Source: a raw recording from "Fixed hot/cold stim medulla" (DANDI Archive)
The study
The authors image calcium by two-photon microscopy in live larval zebrafish while the water flowing past them is warmed and cooled, to ask how neurons of the medulla represent hot and cold stimuli.

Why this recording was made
It is one of many. Optical planes were recorded one after another, each during its own run of the same temperature sequence; this is plane index 1 of fish 73 (6 days post fertilisation, nac -/-; Elavl3-H2B:GCaMP6s). It was not chosen for what it shows and may be uneventful. The single grey panel is aimed at the medulla but can include neighbouring regions. Each small spot is a neuronal nucleus, brighter when its neuron is active. The 171 frames cover 0-1068 s, each a 6.3 s average, so faster changes are lost. Pixels are 0.893 µm (field about 400 µm); contrast is fixed, gamma 0.75, with light smoothing. Motion and bleaching are uncorrected, the focal plane can drift, and the picture may be rotated or mirrored. Approximate water temperatures: 24.7 °C at first; cooling 35-82 s to 20.2; warming 82-110 s, 141-166 s and 199-228 s to 31.8; cooling 315-415 s to 20.4; warming 500-552 s and 632-672 s to 30.7; cooling 738-819 s and 875-931 s to 19.9; warming 983-1017 s to 26.8; cooling to 25.7 by 1055 s; then warming to 27.4.

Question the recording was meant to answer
Does the fluorescence of nuclei in this plane change with water temperature, and if so, where and when?

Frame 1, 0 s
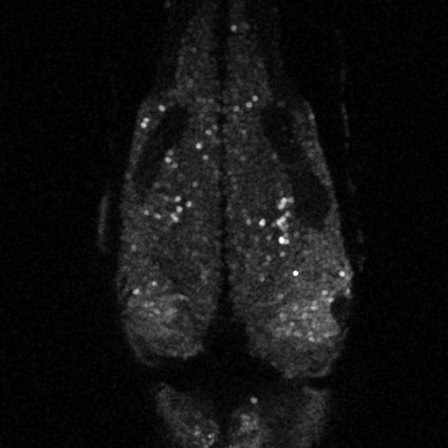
The medulla of a live 6-day-old zebrafish lies across this optical plane as two halves either side of a dark midline. The narrowing end is probably caudal, toward the spinal cord. The broad end is probably rostral hindbrain, perhaps with cerebellar granule cells in its lateral parts. The tissue beyond the dark gap, called midbrain here, could equally be cerebellum: the two halves stay separate right up to the gap, as dorsal medulla beside an open fourth ventricle would, and the recording does not label these regions. GCaMP6s is tethered to histone H2B, so it reports calcium in nuclei; the dark lateral ovals are probably neuropil, where axons and dendrites meet and nuclei are scarce. When a neuron fires, calcium enters the nucleus and the signal decays over seconds, so it reports recent activity rather than single spikes.

In larval zebrafish, trigeminal and other somatosensory afferents are known to carry heat and cold signals into the hindbrain, where circuits shape swimming. Warming and cooling the water will test which neurons here follow temperature, its rate of change, or neither.

At about 24.7 °C, before any change, most nuclei are dim. Brighter ones form loose groups at similar levels in both halves, stronger in one half, with more in the broad rostral tissue. These may be tonically active neurons, but high indicator expression or slight tilt could look the same; a single frame cannot separate them.

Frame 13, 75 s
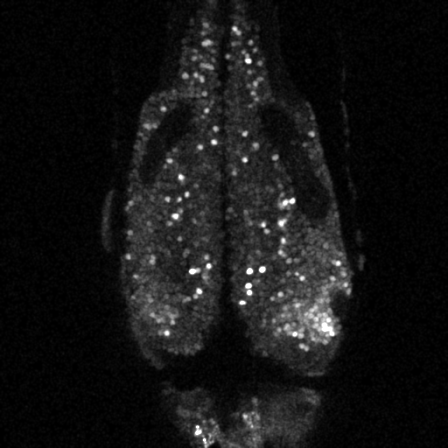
Cooling is recruiting neurons on both sides of the hindbrain, in stages. Activity is sparse until cooling starts at 35 s. By 50 s, a few paramedian nuclei in the broad end have switched on at nearly matching positions across the midline. By 63 s they have been joined by neighbours and by a dense lateral cluster, which is much stronger in one half, though tilt may be hiding its partner. By 75 s, near 20 °C, many nuclei in the narrow caudal end have brightened in both halves.

Because the paramedian nuclei stay bright while cooling continues, their neurons are probably firing repeatedly, though slow nuclear calcium decay would prolong the signal. The early cells may receive cold-afferent drive. The later caudal recruitment could be sensory, or premotor activity during swimming, which is not recorded here. A direct temperature effect on GCaMP would not pick out scattered cells. The plane shifted slightly after 0 s, but the surge came later, in stable tissue. One cooling cannot establish cold tuning.

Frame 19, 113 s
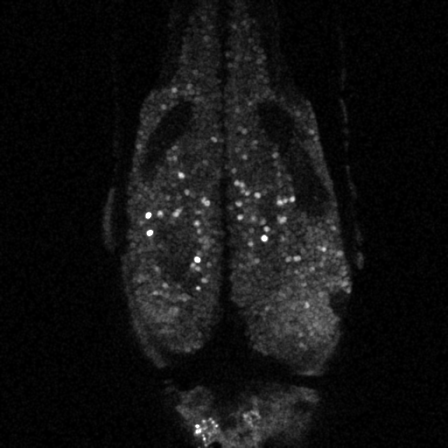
Reversing the temperature exchanges one active population for another. The cooling-recruited neurons stay bright through 82 s, when cooling ends, then fall silent in stages. The caudal nuclei and lateral cluster dim between 88 and 94 s, and most of the early paramedian cells by 101 s. Before fading, scattered nuclei also brighten in the weaker half's lateral area, supporting a hidden or weaker partner cluster. The staggered fading could reflect different input durations or slow nuclear calcium clearance.

As warming proceeds, other neurons switch on: two lateral nuclei in one half by 101 s, then paramedian cells in both halves by 107-113 s, at more caudal levels than most of the early cooling-recruited paramedian group. They may be driven by warming, released from cold-evoked inhibition, or linked to movement. Stable neuropil outlines and a persistently bright cell group beside one neuropil argue against focal drift as the main cause. Later warming steps must show whether the same cells return.

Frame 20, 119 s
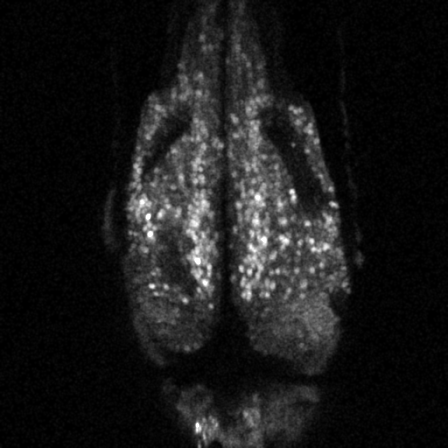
A brief, near-synchronous burst has swept through the hindbrain. Within one 6.3 s average, the scattered active cells of 113 s are joined by well over a hundred neurons, mainly in paramedian columns on both sides, but also in lateral clusters and the strips beside the caudal neuropil. In larval zebrafish, hindbrain neuron classes are known to lie in longitudinal columns ordered by structure and function (PMC4978520), so these columns may be such stripes recruited together.

The burst begins after warming has paused at 110 s, so it does not simply follow rising temperature. It probably accompanies a vigorous swim or struggle, perhaps triggered by the warming: nuclei look smeared, especially in the midbrain tissue, and neuropil outlines have changed, as if the fish moved. Behaviour is not recorded, however, and spontaneous arousal is possible. A focal shift may have exposed some different cells, but it would hardly brighten so much tissue while leaving the broad rostral lobes, possibly cerebellum, dim. The two lateral nuclei active since 101 s remain bright.

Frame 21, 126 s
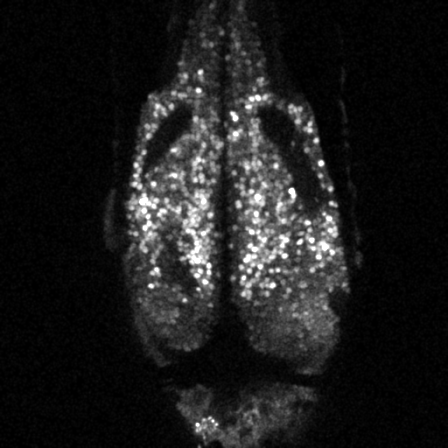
The burst has not faded: nuclear calcium stays high or has climbed further across the hindbrain while the water is between warming steps. "Brief" was premature at 119 s, since the response now spans at least two averages. The paramedian columns and lateral clusters remain bright in both halves, and more nuclei stand out caudally: around the ends of the neuropil, along the strips beside it, and in a few cells next to the midline.

This need not mean continued firing. Calcium enters the nucleus and binds H2B-GCaMP6s slowly, so one vigorous episode late in the previous average could peak here. Nuclei are also crisp again, including the midbrain cluster, so the fish probably stopped moving; less blur accounts for some of the gain, and a small focal change may add some. The broad rostral lobes stay comparatively dim, so recruitment remains regional. A widespread response outside a warming step fits arousal or movement better than temperature coding, but neither is recorded.

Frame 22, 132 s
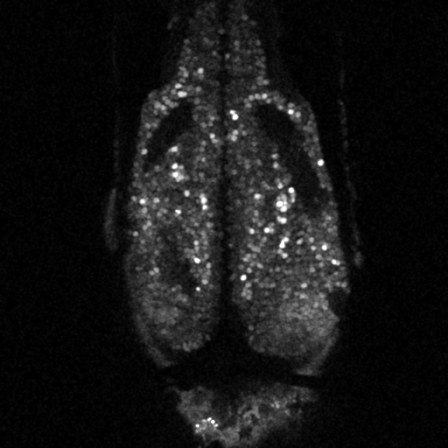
The burst has collapsed while the water is still between warming steps. Most paramedian, lateral and caudal neurons lose most of their nuclear signal within one average, so their firing had probably stopped or fallen sharply. The widespread response filled about two averages, so "brief" was fair after all. The rostral lobes keep their dim baseline, arguing against a general loss of fluorescence.

A smaller population now stands out. Tight clusters just medial to the neuropil brighten in both halves, at roughly but not exactly matching levels, although their nuclei were modest or dim at 126 s. They could be released from inhibition as the burst ends, or be recruited late, perhaps by movement feedback. However, the midbrain cluster has changed shape, so a small focal shift may have exposed some of them.

The caudal pair beside the midline and one lateral nucleus stay bright, suggesting continued firing or slower calcium clearance. Neither group can yet be called heat-tuned.

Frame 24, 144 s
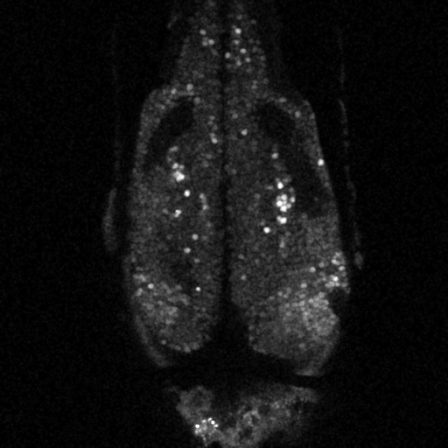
The hindbrain has finished quieting after the burst, leaving a small, persistently active population, and a new set of neurons is switching on as warming resumes at 141 s. Most paramedian and lateral nuclei fade by 138 s, while the clusters medial to the neuropil stay bright in both halves through 144 s. Since neighbouring nuclei lose their signal within one or two averages, these neurons are probably still firing, though slower calcium clearance is possible. The long-bright lateral nucleus also persists, but the caudal midline pair fades, so slow clearance probably explained its signal.

By 144 s, scattered nuclei in the narrow caudal end and lateral groups beside the rostral lobes have brightened on both sides, and the lobes themselves have become slightly brighter. These cells could respond to warming or accompany movement. A few caudal nuclei were already rising at 138 s, so averaging leaves their order relative to warming onset uncertain. Caudal nuclei also brightened during cooling, which cautions against calling this region heat-specific.

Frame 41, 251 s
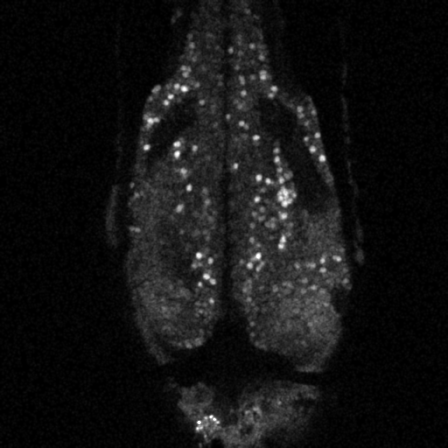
Heat now coincides with a second broad, bilateral recruitment. A first came at 220 s, while the water was still warming near 31 °C: strip nuclei beside the neuropil, caudal cells and rostral paramedian groups brightened within one average in both halves, and most had faded by 226 s, leaving some strip nuclei active. By 251 s, about 20 s after warming ended, the same regions light up again, with about twice as many bright nuclei as one average earlier. Two short surges about 30 s apart fit repeated transient drive, such as swim bouts, better than slow integration of heat or a plain report of absolute temperature. Heat may still make such bouts likelier, but behaviour is unrecorded. Nuclei are crisp and the neuropil outlines largely preserved, so blur or a large focal shift is unlikely to explain it.

Earlier candidates track warming poorly. The caudal cells of 144 s had faded by 151-157 s, while warming continued, so they were probably transiently driven or movement-linked. The lateral group beside one rostral lobe brightened again at 182 s, during the pause. The cluster medial to the neuropil in one half stays active through both warming and pauses, fluctuating in strength, which suggests ongoing firing rather than slow calcium clearance alone.

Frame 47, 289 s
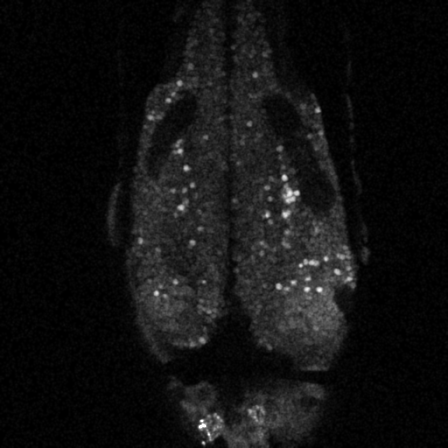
The broad recruitment has collapsed while the water is still near 31.8 °C. Most paramedian and caudal neurons lose their signal within one average, by 258 s, and many strip nuclei dim too. Some rostral paramedian nuclei and strip cells rise again weakly at 270 s, then fade by 276-283 s. Steady temperature therefore does not hold these neurons active, weakening the 251 s suggestion that they report absolute heat; a transient drive such as a swim bout now fits better, though adaptation to heat is possible.

Two populations outlast it. The cluster medial to the neuropil in one half stays bright throughout, so its neurons are probably firing tonically. The nuclei bordering the rostral lobe in that half stay active after 258 s, and more stand out by 289 s, with a few partners opposite. They could be integrating sustained heat, but the neuropil outlines and midbrain cluster have changed, so focal drift may have exposed some of them.

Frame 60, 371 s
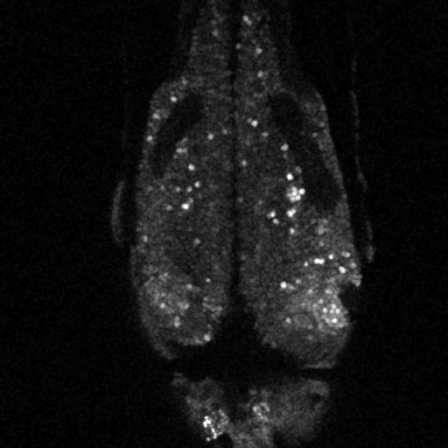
Renewed cooling is recruiting a dense group of neurons in the lateral part of each rostral lobe, far more strongly in one half. The lobes are diffusely bright at 346 s; single nuclei emerge by 358 s, and a packed cluster, with weaker partners opposite, by 371 s, when caudal nuclei are also active. These may be cerebellar granule cells receiving thermal or motor input. A lateral cluster and caudal cells also joined the first cooling, so a cooling response may be recurring, though their identity is unconfirmed. The water is probably still in the mid-20s, favouring falling temperature over absolute cold. Outlines are largely preserved, but drift could contribute.

A bilateral surge at 327 s, including paramedian and neuropil-side neurons, had faded by 346 s. A weaker one at 302 s preceded cooling, so swimming or spontaneous activity is plausible.

The medial cluster and much of the row bordering the rostral lobe remain active as heat is withdrawn, weakening the row's earlier heat-integration interpretation.

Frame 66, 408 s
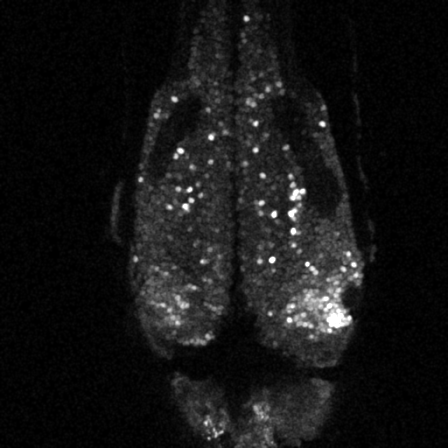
Continued cooling is steadily strengthening the lateral rostral-lobe response, unlike the earlier bursts that filled and collapsed within a few averages. In the stronger half, the packed cluster brightens through 408 s and the active area extends medially, while the opposite lobe stays weaker and patchier. If these are granule cells, more may be crossing threshold as the water cools, although slow nuclear calcium could also accumulate under constant drive. This growth during a probably similar cooling rate weakens the 371 s preference for falling temperature over absolute cold.

The neurons medial to the neuropil also strengthen in both halves around 390 s, while part of the row bordering the lobe fades and different nuclei stand out there. A small focal shift may explain some of that exchange, but less readily the lobe's progressive rise.

By 402-408 s, a rostral paramedian nucleus switches on, with a weaker counterpart opposite. They resemble the first cooling's early cells; if they are the same, appearing this late suggests a cold threshold.

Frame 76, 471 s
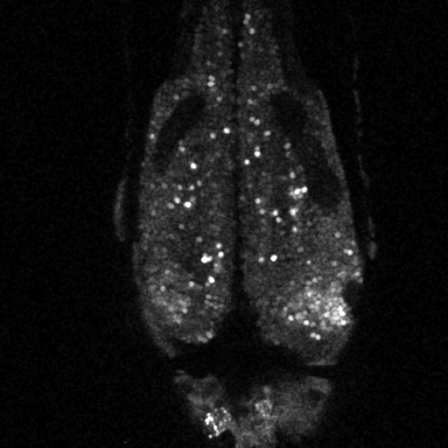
Steady cold now separates two populations that joined during cooling. Just after cooling ends at 415 s, paramedian neurons near the rostral lobes strengthen. In the half with the weaker lobe, two tight groups are bright by 421 s and stay so through 471 s, with fewer partners opposite. In water held near 20 °C, they are probably still firing and reporting cold itself; slow nuclear calcium clearance alone would hardly sustain them this long. If they are the first cooling's early cells, which faded on warming, the coming warming should silence them.

The lateral lobe response instead peaks around 421-427 s and then wanes over tens of seconds, losing its saturated core and most bright partners opposite. These putative granule cells may adapt to cold or follow falling temperature with a lag, so the 408 s tilt toward absolute cold was premature for them.

The cluster medial to the neuropil also dims. Changing neuropil and midbrain outlines suggest slight drift after 427 s, which could explain some losses and a few newly bright paramedian nuclei.

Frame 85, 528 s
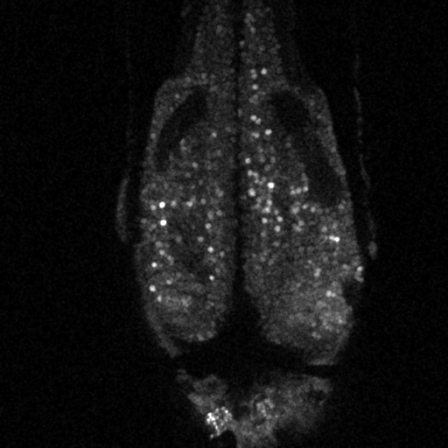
Warming is replacing the cold-active population with a different one, as it did after the first cooling. The rostral paramedian groups of the half with the weaker lobe, predicted to fall silent on warming, are nearly gone by 528 s. However, they were already weaker by 490-503 s, before the water had warmed much, so adaptation probably contributes. Two opposite partners instead strengthen around 503-515 s and vanish by 528 s.

The putative granule cells of the stronger lobe fluctuate but stay active until about 503 s, then fade steadily. The 471 s note overstated their waning: part of their response persists in steady cold and is lost with warming.

Between 515 and 528 s, caudal paramedian nuclei, two lateral nuclei and cells beside both rostral lobes light up. The pattern and latency of 20-30 s resemble the first warming, favouring a warming-related drive. But the medial neuropil-side cluster dims abruptly too, so movement or focal shift may contribute.

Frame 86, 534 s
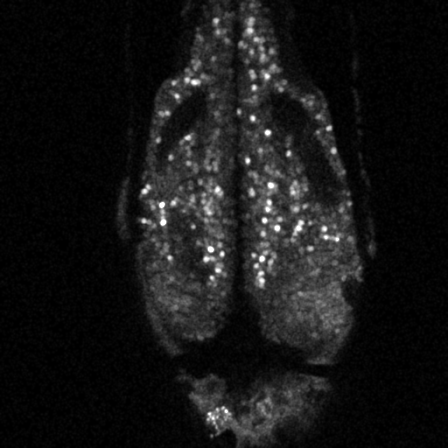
A burst now sweeps the hindbrain while the water is still warming. Within one average, neurons switch on throughout the narrow caudal end, along both strips beside the neuropil, and in paramedian groups near the rostral lobes on both sides, while the lobes lose most of their bright nuclei. It comes about 34 s after warming began, close to the 37 s of the first warming, and again follows activation of two lateral nuclei and caudal paramedian cells, most still bright. Warming may therefore recruit a small sensory or premotor group before triggering a vigorous swim, though behaviour is unrecorded and the 327 s surge came during cooling. This repeat weakens the 126 s preference for arousal unrelated to temperature.

The rostral paramedian cells lie near the earlier cold-active groups; if they are the same, they do not report cold alone. Some paramedian and lobe-border nuclei vanish faster than nuclear calcium usually clears, suggesting a small focal shift, which cannot easily explain such widespread brightening.

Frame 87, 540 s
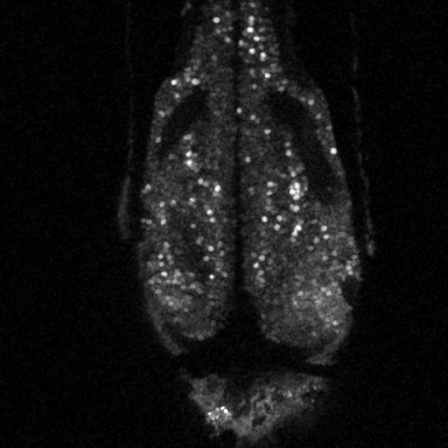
The second burst is already collapsing although the water is still warming, so its neurons were driven by a transient event, perhaps a swim, rather than by rising temperature itself. Most paramedian nuclei near the rostral lobes and many lateral cells lose much of their signal within one average, sooner than in the first burst. A subset in the caudal end and neuropil strips stays bright.

As they fade, the cluster medial to the neuropil brightens strongly again, and two nuclei light up beside the opposite neuropil. The same exchange followed the first burst at 132 s. The repeat makes release from burst-linked inhibition, or late movement feedback, more plausible.

Scattered nuclei also brighten in both rostral lobes. If they are granule cells, they may be receiving motor-related input. Their activity during warming means the 528 s note linked lobe silence too closely to warming. However, the midbrain outlines have changed again, so a small focal shift could be returning some of these cells to view.

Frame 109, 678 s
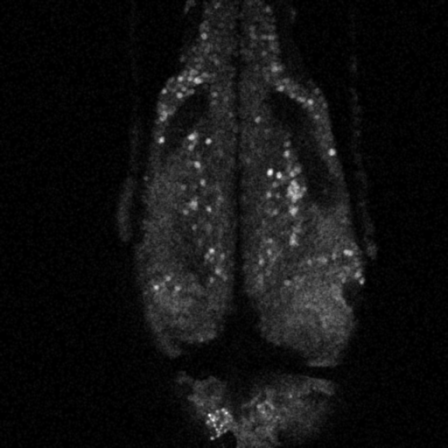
The hindbrain quiets after the second burst, then bursts again in water that has hardly changed. Caudal neurons outlast the rest, peaking at 547 s and fading by 559 s, and paramedian tissue is sparse through 622 s. At 628 s, near 25 °C and at most a few seconds into the next warming step, strips, paramedian columns and lateral groups light up in both halves within one average, more than doubling the bright nuclei; most are dark by 634 s. Smaller surges at 660 s, 28 s into warming, and at 678 s, just after it ends near 30.7 °C, favour the strips and paramedian groups.

Since the largest of the three surges needed neither heat nor rewarming from cold, swim bouts or spontaneous arousal fit better than a heat threshold, though behaviour is unrecorded and heat could still make bouts likelier.

The cluster medial to the neuropil persists throughout, dimmest around 622 s. It brightens by about half as the 628 s burst fades, with no clear focal shift, which strengthens release from inhibition or movement feedback as its cause. Lobe groups brighten in different halves at 584 and 635 s, the latter just after the burst, so steady warmth does not hold them active.

The midbrain cluster is abruptly reshaped at 678 s, so a focal shift may have exposed some nuclei, including two beside the medial cluster.

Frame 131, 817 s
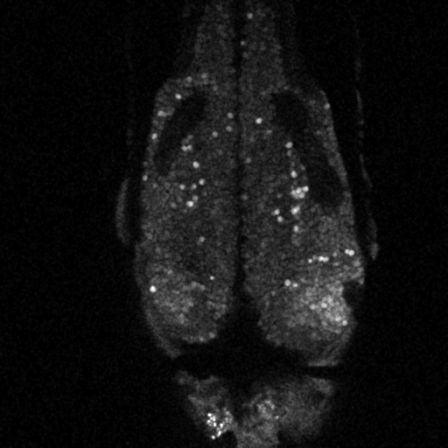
A third cooling is again recruiting the dense neurons of the lateral rostral lobes, more strongly in the same half. That lobe brightens diffusely by 773 s, a few nuclei stand out by 792 s, and a packed cluster by 817 s, when its mean signal is about half above the warm-water level, with a weaker, patchier response opposite. The delay, about 55-80 s after cooling began, resembles the second cooling. The water is probably only in the mid-20s, yet the lobe is somewhat brighter than at the start and clearly brighter than when similar temperatures were reached by warming at 552-622 s. Direction of change or relative cooling therefore explains these putative granule cells better than absolute cold.

Three short bilateral surges interrupt the interval: at 704 s in steady heat, weakly at 754 s, and at 779 s during cooling. Strip and rostral paramedian neurons brighten, and the paramedian cells fade again within one average. Their appearance in both steady heat and cooling argues against a heat threshold; swim bouts or spontaneous arousal fit better.

No rostral paramedian group stays active as it did in the cold, consistent with a colder threshold; the next cooling step will test this. The medial cluster persists with fewer bright nuclei, perhaps through slight drift.

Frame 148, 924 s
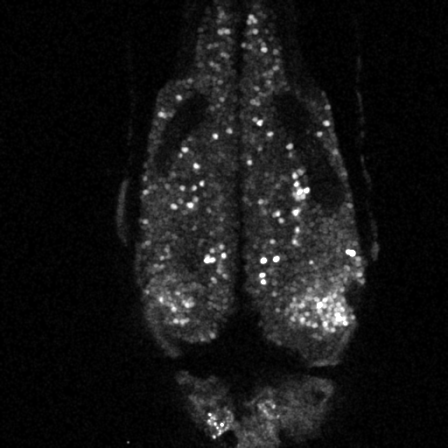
The final cooling step strengthens one cold response and brings back another. The putative granule cells of the stronger rostral lobe do not fall silent when cooling slows at 819 s: individual nuclei fluctuate, but the lobe holds a nearly steady, moderate level through 886 s, then climbs from 892 s and by 924 s is much brighter and spreads medially, with weaker partners opposite. A sustained response in water drifting near 25 °C, followed by a stronger one in colder water, fits graded cold relative to the preceding heat better than a response only to falling temperature.

The rostral paramedian groups join two short bilateral surges at 861 and 879 s, but otherwise stay largely silent until 905-911 s, then light up in both halves by 924 s, near 20 °C. Cold evidently recruits them repeatedly. They switched on in warmer water during the first cooling, at about 23-24 °C rather than 21-22 °C, which argues against a fixed threshold; thermal history may shift it.

The surge at 879 s, soon after cooling resumed, also recruits strip and caudal neurons. The medial neuropil-side cluster and more caudal nuclei brighten by 886 s and stay active, perhaps through cold input or swimming. Preserved outlines make drift an unlikely main cause.

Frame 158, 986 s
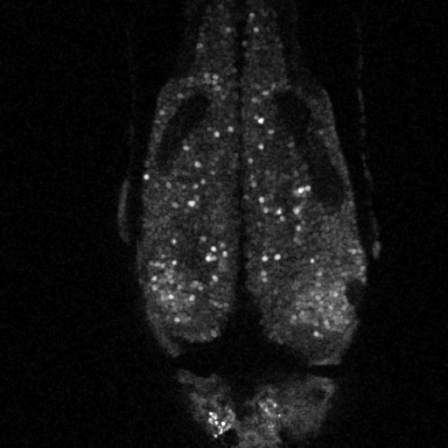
Held cold keeps the rostral paramedian neurons firing, and their signal then drops sharply as warming begins. In both halves these groups gain a few members by 936-942 s and stay bright through 974 s, over 40 s after cooling ended, so they probably report cold itself rather than falling temperature. Most occupy positions that were also active in the second cooling, and over half match the first, so largely the same neurons return. By 986 s, about 3 s into warming, they are much dimmer but not silent. That is fast for nuclear calcium and may mean their drive stopped slightly earlier.

The putative granule cells of the stronger rostral lobe behave more similarly than before: they hold near their maximum through 955 s, slip only slightly by 974 s, and fall to a fraction of their response by 986 s. Here held cold sustains them with little adaptation, unlike the second cooling, when about half their response was lost in steady cold.

The medial neuropil-side cluster instead fades from about 942 s, while the water is still cold, and caudal neurons dim by 986 s. Tissue outlines have not clearly changed by 986 s, so a focal shift is unlikely to explain these losses together. Lateral nuclei still bright in the weaker lobe argue against uniform signal loss.

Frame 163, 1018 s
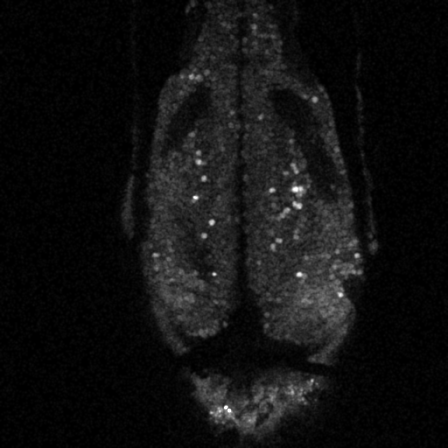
Rewarming has silenced the cold-active neurons and then triggered a further hindbrain burst. The rostral paramedian groups are nearly gone by 993-999 s, and the stronger lobe's putative granule cells fade to a diffuse glow by 993-1005 s, as expected if both lose cold drive. Two nuclei beside that same lobe brighten by 999 s; at 1005 s neurons light up in the caudal end, along the neuropil strips and in paramedian columns on both sides, more densely in the stronger-lobe half. The burst collapses by 1011 s while warming continues.

It comes about 22 s after warming began, in water probably near 24 °C, as the bursts at 119 and 534 s came 34-37 s after warming from about 20 °C. Each return from cold has thus been followed by a burst, but the burst at 628 s came near a steady 25 °C, so rewarming may make bursts likelier without being required. A swim may be the link, but is unrecorded.

As before, the medial neuropil-side cluster then brightens, with a row opposite by 1018 s. This repeat again fits release from inhibition or movement feedback, but the midbrain tissue is reshaped at 1011-1018 s, so here a focal shift may expose some of these cells.

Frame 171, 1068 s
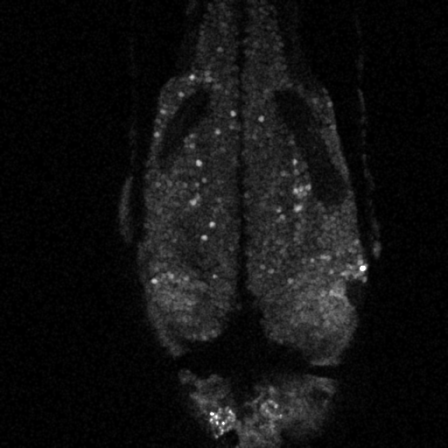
After the rewarming burst the hindbrain quiets to its persistent population, then at 1043 s another surge recruits caudal neurons, both neuropil strips and the paramedian columns, more densely on the medial cluster's side. It has largely collapsed by 1049 s. The water was then probably near 26 °C and cooling slightly, so, as with the surges at 327 and 628 s, a swim or spontaneous arousal fits: warming from cold may make such bursts likelier, but is not required.

As the surge fades, the medial neuropil-side cluster and its opposite row strengthen modestly. A group in the rostral lobe on that side brightens too, then dims by 1062 s while slight cooling was still possible until about 1055 s. If these are granule cells, motor-related input explains this better than cooling alone.

By 1068 s paramedian tissue is sparse again, with the medial cluster and opposite row dimmer but still active, probably firing tonically. Reshaped midbrain tissue indicates focal drift, which could explain the newly bright nuclei at the lateral lobe edges.

